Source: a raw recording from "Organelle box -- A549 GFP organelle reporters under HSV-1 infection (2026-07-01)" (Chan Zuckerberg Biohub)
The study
Live human A549 lung adenocarcinoma cells, each well carrying one GFP-tagged organelle marker, are left uninfected or given mCherry-tagged herpes simplex virus 1 (HSV-1) at MOI 3, and imaged on a spinning-disk confocal every 3 h.

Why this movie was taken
It is one of 16 fields from infected well B4 with the ACTB (actin cytoskeleton) marker; 9 uninfected fields come from well A4. The collection pairs organelle reporters with infection; this field was not chosen for what it shows. Top left: GFP-ACTB, maximum projection that may not span the full cell depth. Top right: label-free phase reconstructed from brightfield, one plane. Bottom left: viral mCherry, which fills infected cells, one plane. Bottom right: Hoechst (DNA), one plane. Seven frames at 0, 3, 6, 9, 12, 15 and 18 h after virus was added; 0.351 µm per pixel. Fluorescence is shown at fixed contrast with gamma 0.7, and bright parts can saturate. Bleaching, drift and focus are uncorrected. Cells can move, divide or detach unseen between frames, and single planes can miss out-of-focus structures. Fields of one well may overlap and are not independent replicates.

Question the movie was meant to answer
Do the actin marker, cell shape, nuclei and viral mCherry signal change over 18 h after virus addition, and if so, when and in which cells?

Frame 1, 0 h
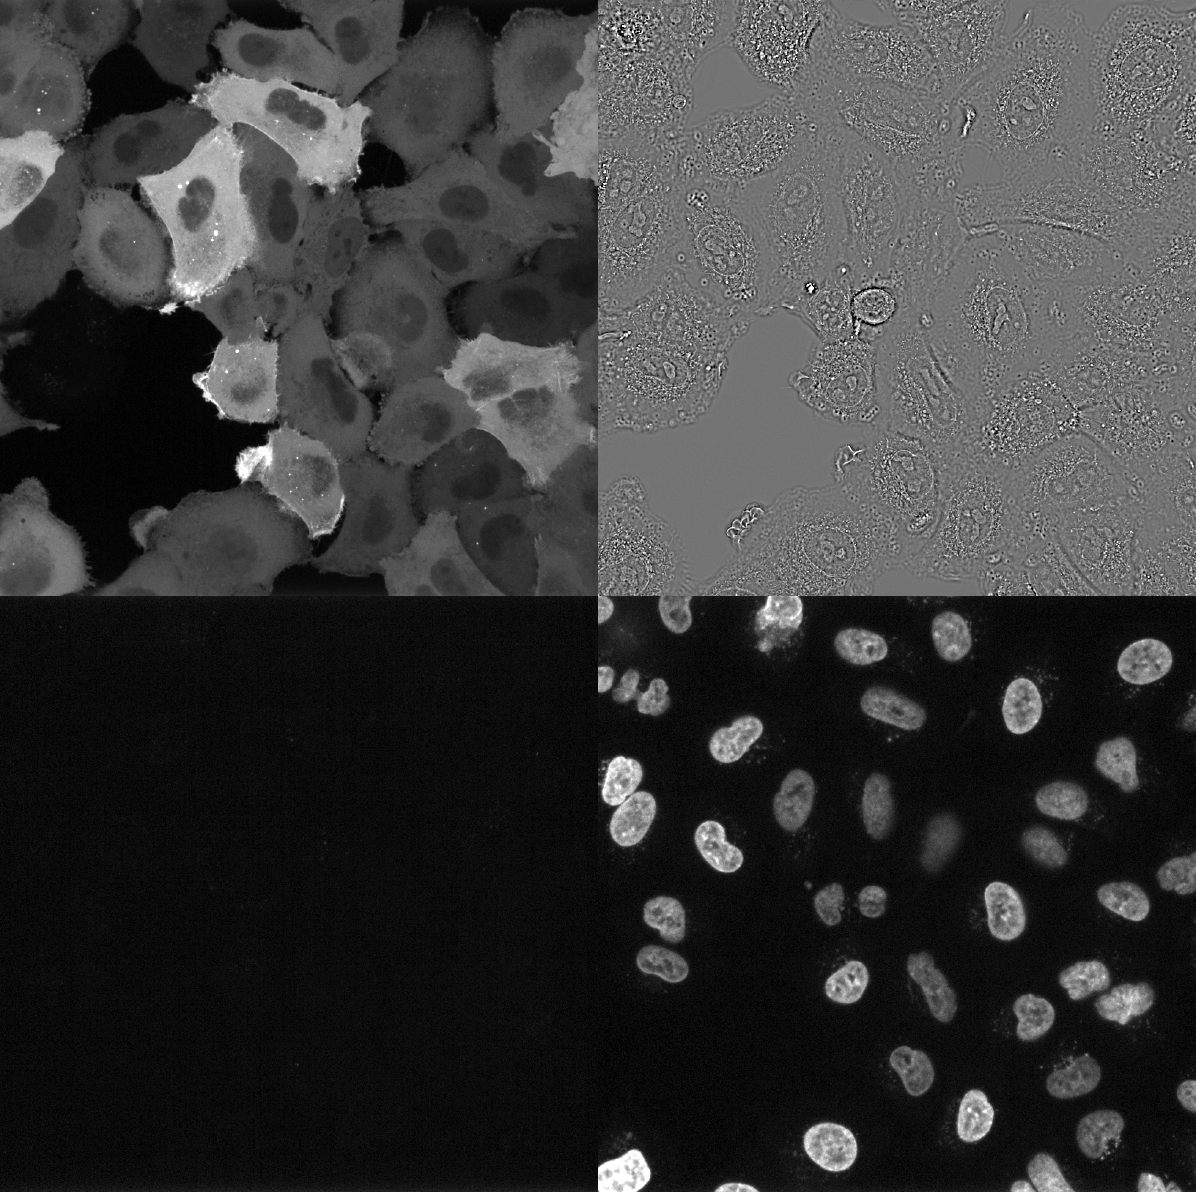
These A549 cells are a lung epithelial sheet whose shape depends on actin turnover: monomers join filaments at the cell edge, push the membrane outward, and are recycled through a soluble pool. GFP-ACTB reports both pools, so the diffuse cytoplasmic signal is probably mostly monomer and fine unresolved mesh, while bright edges mark dense filaments. The cells are spread and motile, with short spikes along many margins and strong ruffles on a few cells bordering the open gap. Reporter level differs widely between neighbours, most likely reflecting expression, so each cell is best compared with itself.

HSV-1 must fuse with the cell, travel to the nuclear pore and release its DNA before viral genes can be expressed. No cell shows mCherry above background, as expected at virus addition; this cannot tell us which cells have taken up virus. Most nuclei are smooth ovals with textured chromatin and dark gaps that probably include nucleoli, giving a baseline for later viral remodelling of the nucleus. A few are lobed or small, and one rounded cell near the gap has a small nucleus, perhaps after division or under stress. Such variation precedes any detectable viral expression, so rounding alone will not identify infection.

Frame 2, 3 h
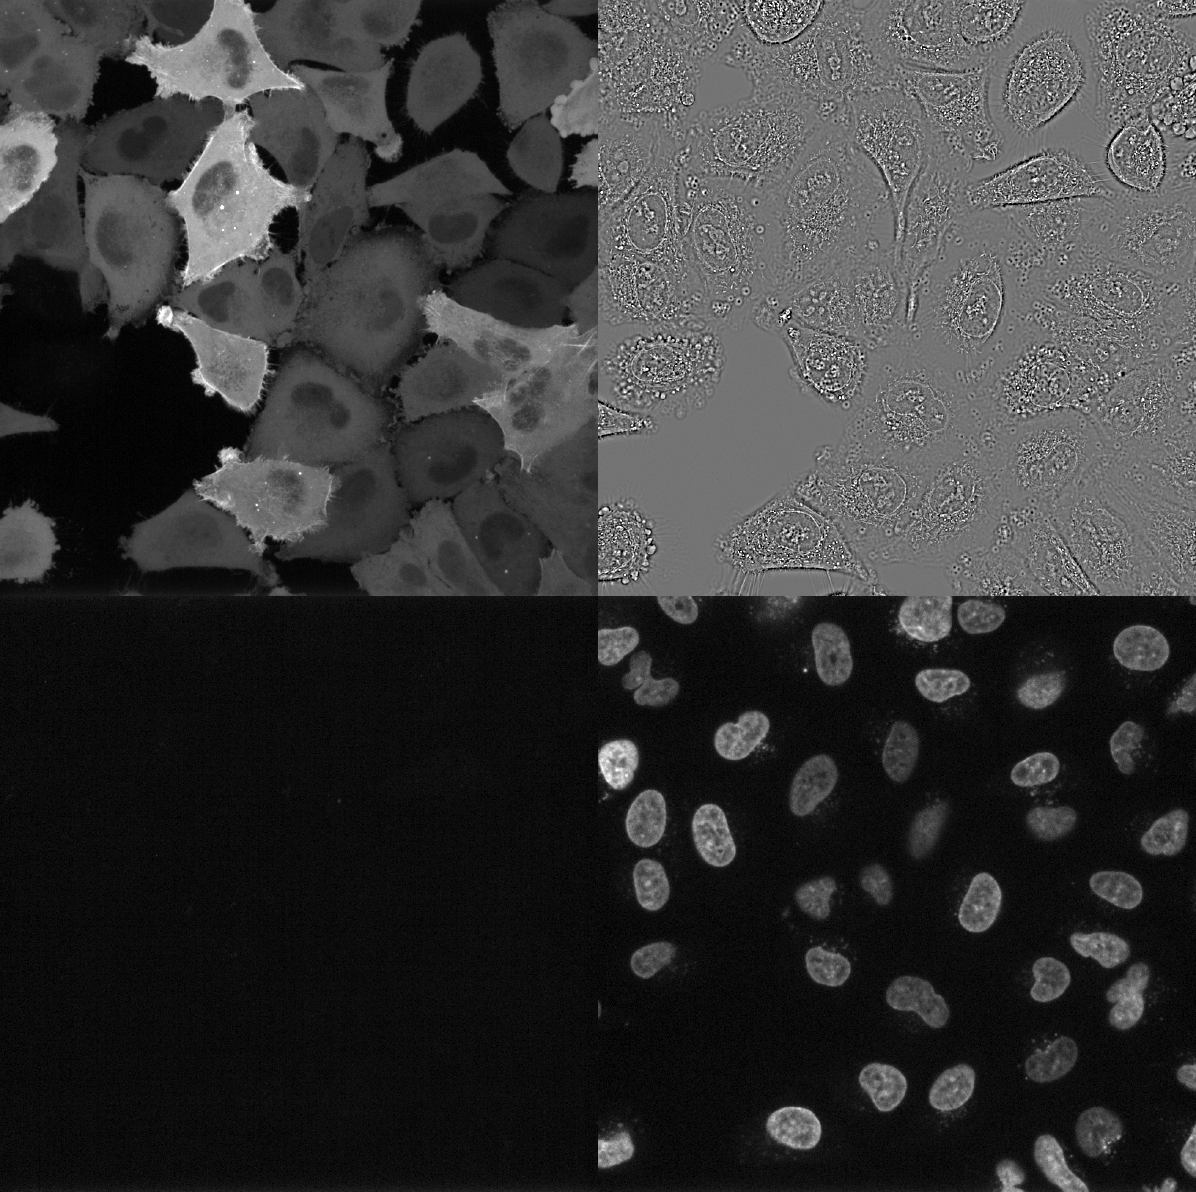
Several cells have pulled in their margins, opening small gaps in the upper part of the sheet. One spread cell there is now a compact oval fringed with fine spikes, its neighbour has narrowed to a wedge, and a cell bordering the large gap has become triangular, trailing straight fibres that look like retraction fibres still stuck to the substrate. Myosin pulling on actin while adhesions release would produce this shape. Cofilin-driven actin reorganisation accompanies HSV-1 entry into neuronal cells (PMC8785254), but handling at virus addition could also act here, and many neighbours remain spread.

The wedge-shaped cell now has a whole-cell mCherry signal just above background, so viral gene expression has probably begun there as it contracts. The oval may carry a weaker trace; all others are at background, where entry and early transcription could be under way unseen. Nuclei keep smooth outlines and textured chromatin. Hoechst has dimmed by about a third, against 14–21% in two uninfected fields, so bleaching alone is a weak explanation; focus or altered chromatin could add to it.

The rounded cell near the gap has flattened beside a neighbour with a similarly small nucleus, making recent division more likely than stress.

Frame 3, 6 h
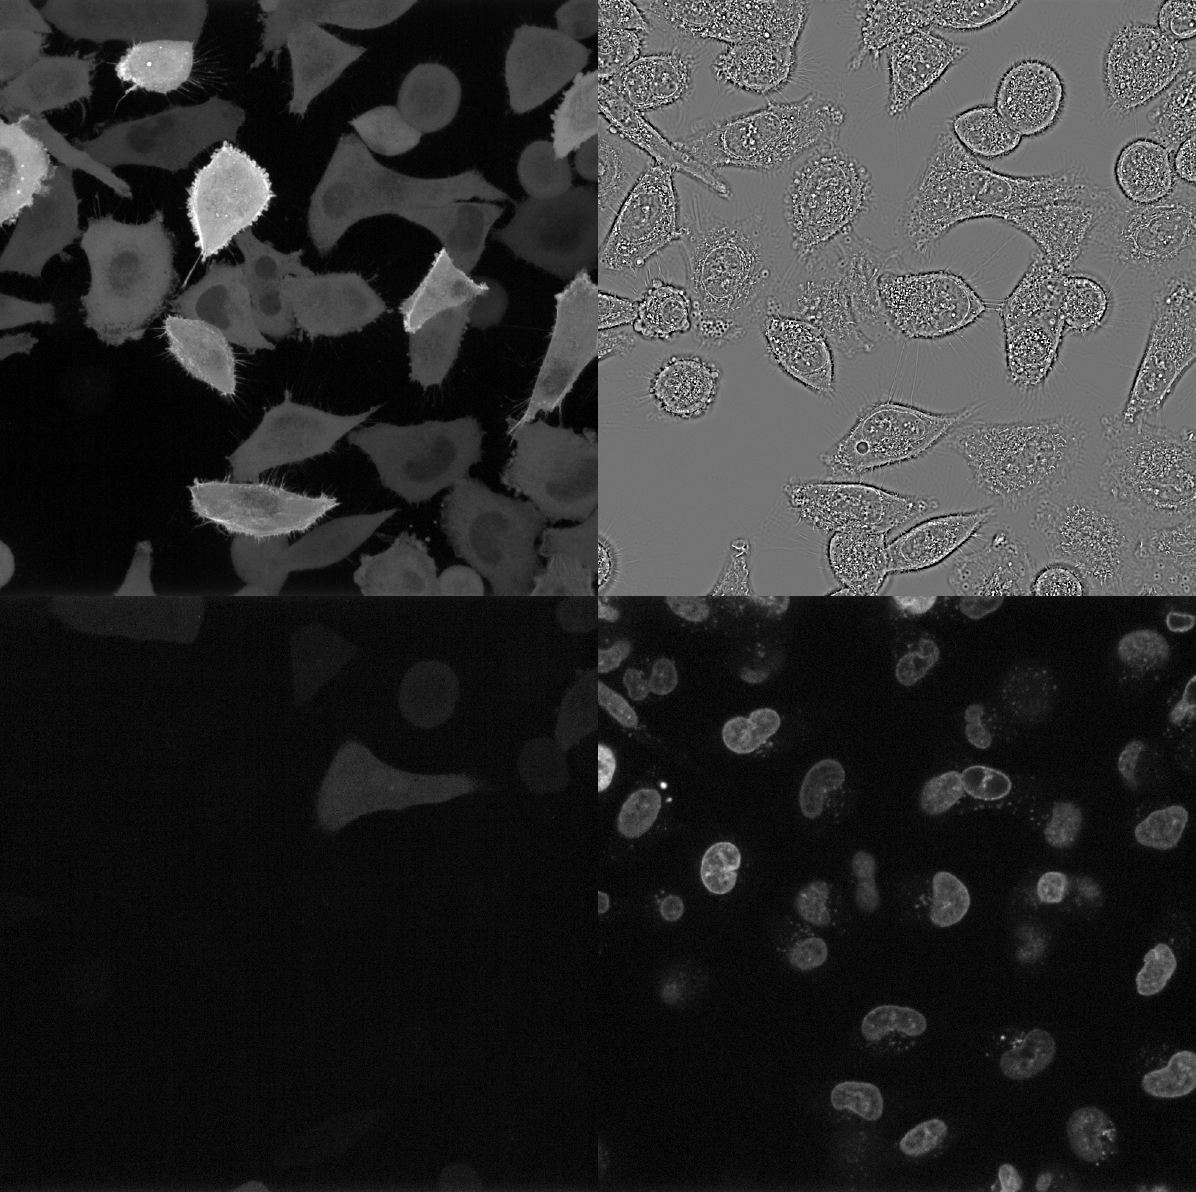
The sheet is coming apart as most cells contract and lose contact with their neighbours, cell cover falling from about 78% to 54% of the field, while viral gene expression becomes plain. mCherry faintly fills several cells, most strongly a stretched cell in the upper right, which has brightened from its trace at 3 h, so entry and viral transcription have succeeded there.

Shape change is more widespread than mCherry. Most of the cells richest in GFP-ACTB have shrunk into teardrops and spindles fringed with fine spikes, one trailing a thin fibre, without clear mCherry, although one at the right edge is positive. Myosin tension with weakening adhesion is the likely cause; their brighter GFP partly reflects thickening. Uninfected sheets in another well keep spreading over the same interval, so infection still below mCherry detection is the better explanation, though a stress confined to this well is not excluded.

A few nuclei now have a sharp Hoechst rim, one of them in the stretched cell. In Vero cells, growing replication compartments push chromatin outward from about 4 h (PMC6832731). The stretched cell now also encloses a second, still textured nucleus that lay in a neighbour at 3 h, with mCherry even across both, so the two cells have probably fused, unless they overlap. Blurred nuclei in rounded cells probably lie above the focal plane.

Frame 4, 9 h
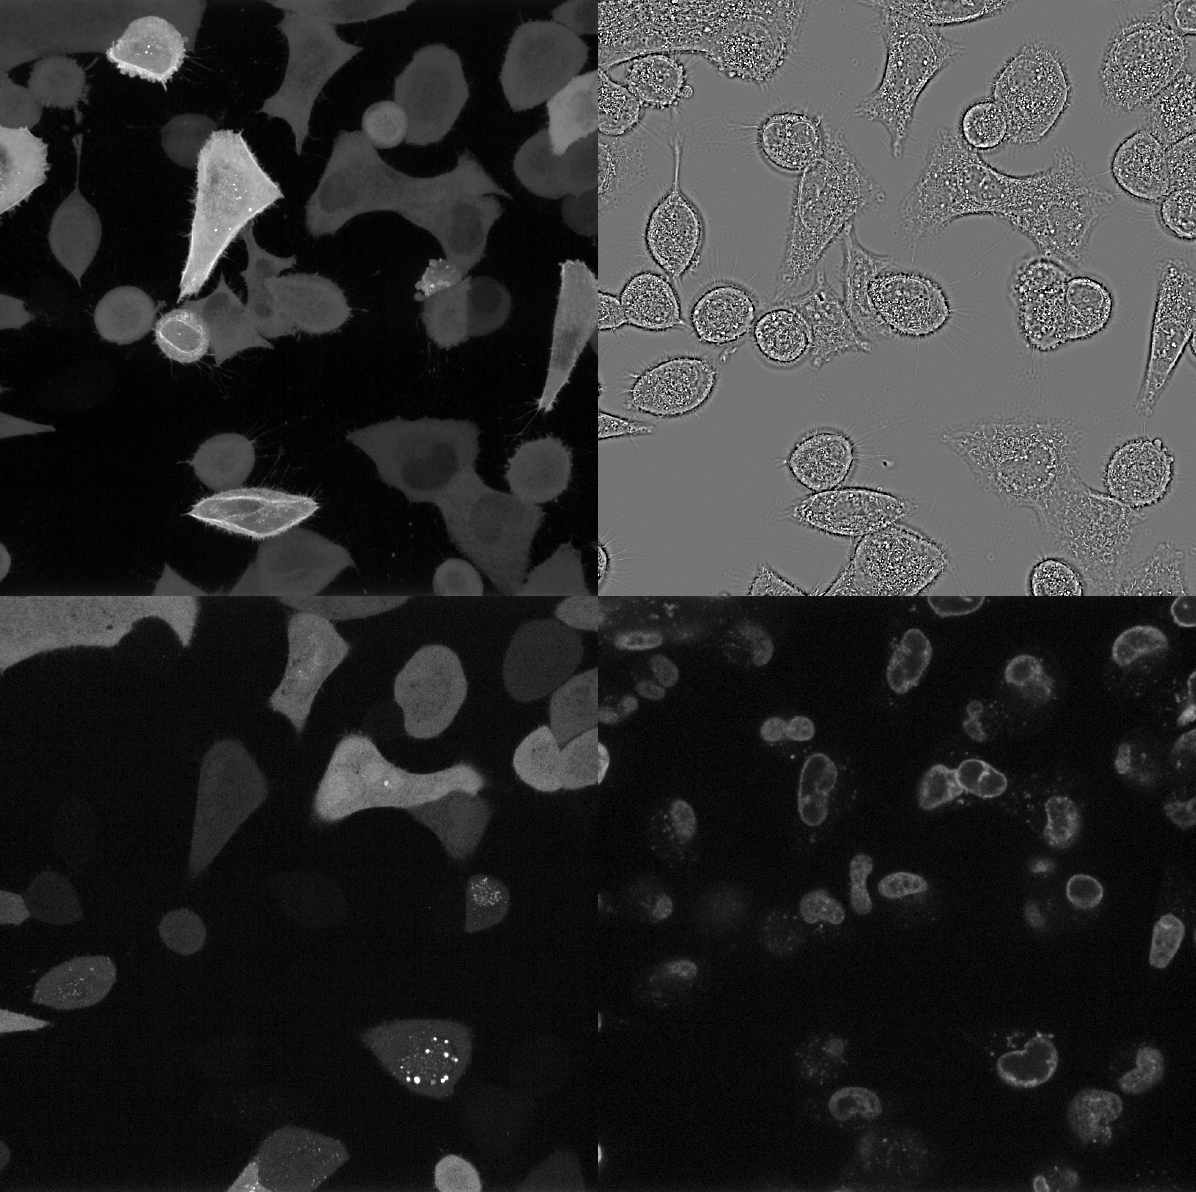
Viral gene expression has risen sharply since 6 h: mCherry now fills many cells, and the stretched cell that led is much brighter. Two of the contracted, GFP-ACTB-rich cells that lacked clear mCherry now show it faintly, which favours early infection over culture-wide stress for them. One has elongated into a kite; the other has rounded, with dense cortical actin. Shape and viral output remain loosely coupled, since the stretched cell stays spread while a spindle with sharp actin bundles and several rounded cells have little mCherry. Long fibres left beside rounding cells indicate retraction. One actin-rich cell has collapsed into bright blebs, perhaps dying.

More nuclei now have a Hoechst rim around a dim interior, strengthening the case for viral replication compartments displacing chromatin. In a spread cell and a rounded one, mCherry puncta overlie such nuclei. They may mark viral protein accumulating at assembly sites, or aggregates; without knowing the tagged protein, this is a guess.

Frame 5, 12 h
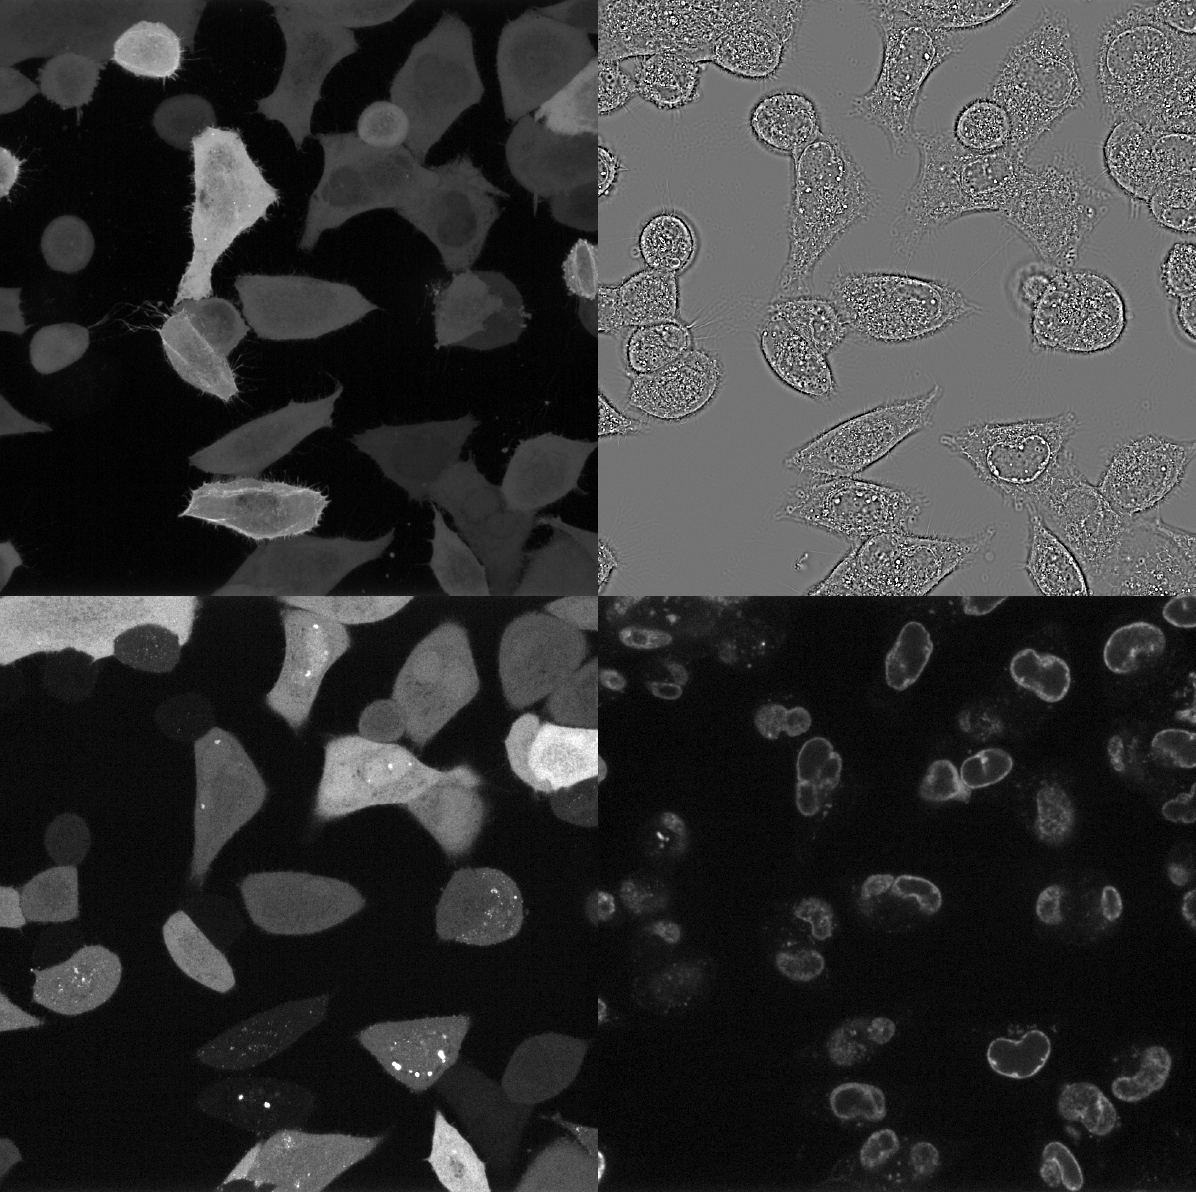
Viral gene expression keeps climbing, but contraction partly reverses. mCherry is now detectable in most cells, though its level still varies widely, and the actin-bundled spindle that had little at 9 h now carries puncta over a faint background. Several rounded cells have re-spread into polygons or spindles, while the round, cortical-actin-rich cell has elongated, with an oblique actin bundle and trailing fibres. These cells can evidently still rebuild adhesions and reorganise actin during infection, so the rounding described at 6 and 9 h was not a one-way collapse. A later viral effect on Rho signalling, or recovery from a stress in this well, could explain it.

The central cell has grown into an almond with nearly twice its 9 h mCherry-positive area. The small, mCherry-negative neighbour beside it no longer has an outline of its own, and its nucleus now lies inside the almond's evenly filled cytoplasm. HSV-1 glycoproteins can fuse cells, so the two have probably merged, although one lying over the other could look similar.

Nuclear remodelling has advanced: more nuclei show a thin, smooth Hoechst rim around a dim interior, and the puncta-rich spread cell's kidney-shaped nucleus now stands out sharply in phase. This fits expanding replication compartments pressing chromatin against the envelope. Its puncta have also grown or merged, whether as assembly sites or aggregates.

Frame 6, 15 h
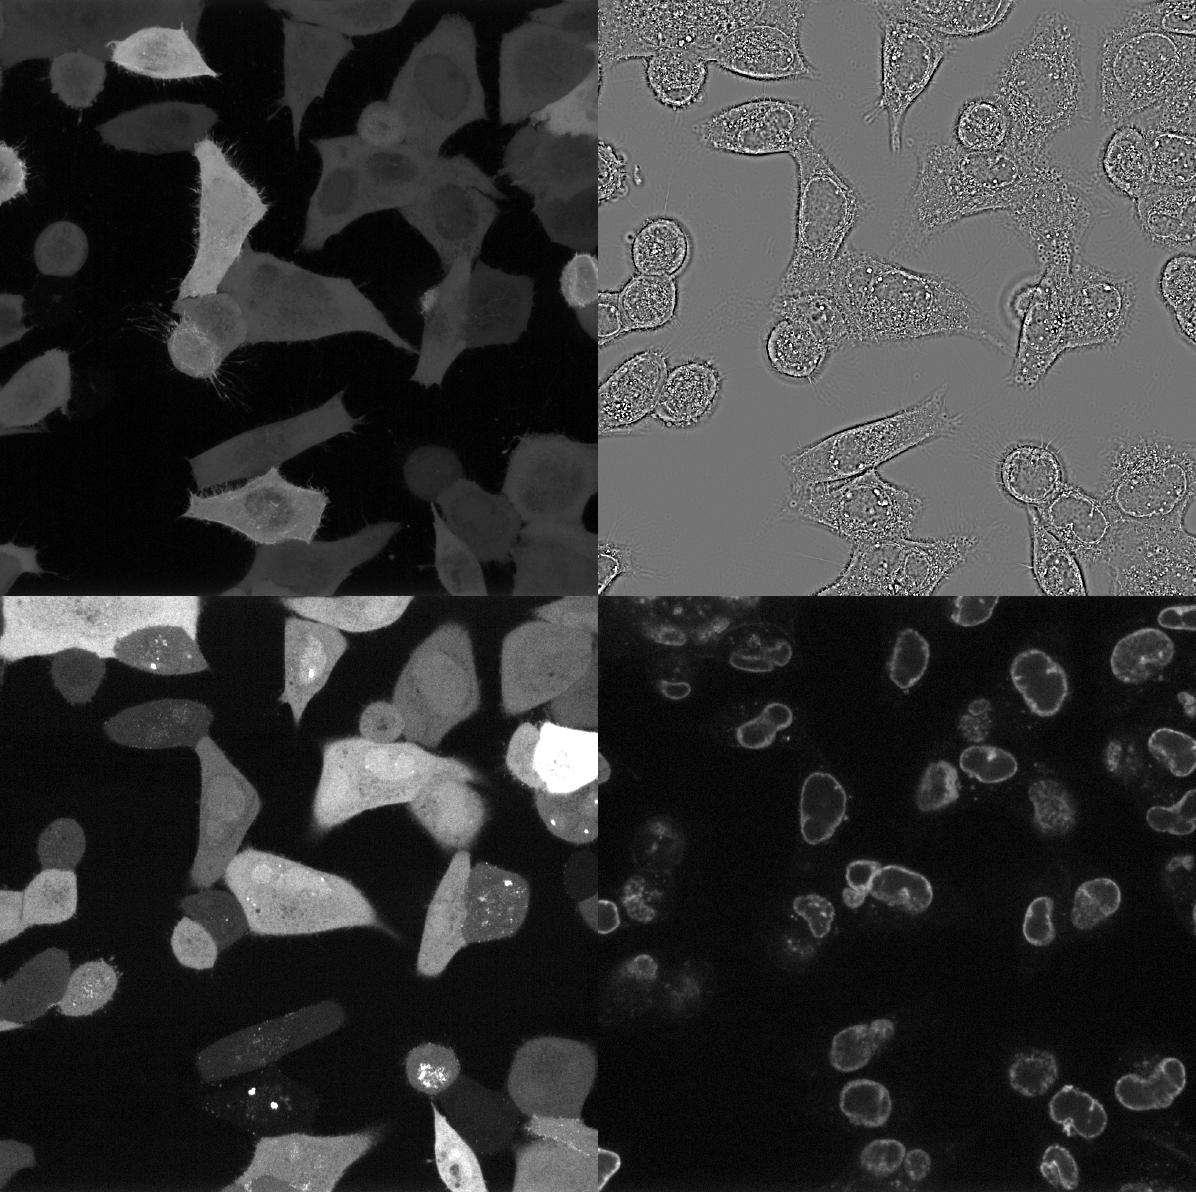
Infection is advancing in most cells, yet their shapes diverge. Several rounded or compact cells re-spread: the almond-shaped central cell becomes a broad triangle with a thin tail while its mCherry rises, so strong viral expression still permits adhesion and protrusion. Others contract again. The spread cell with large puncta has rounded, gathering its puncta into a tight cluster, and the cell with the oblique actin bundle has lost it and balled up amid retraction fibres. The actin-bundled spindle is now a polygon without its sharp edge bundles. Shape therefore keeps cycling, probably through shifts in Rho-driven contractility, rather than tracking viral output.

Some nuclei have swollen and smoothed: the kite-shaped cell's lobed nucleus is now one large oval with a Hoechst rim, and an indented nucleus in the upper right has filled out. Growing replication compartments probably inflate them, though flattening and focus may contribute. mCherry is also brighter inside several nuclei than in their cytoplasm, suggesting nuclear accumulation or fewer organelles excluding the reporter there.

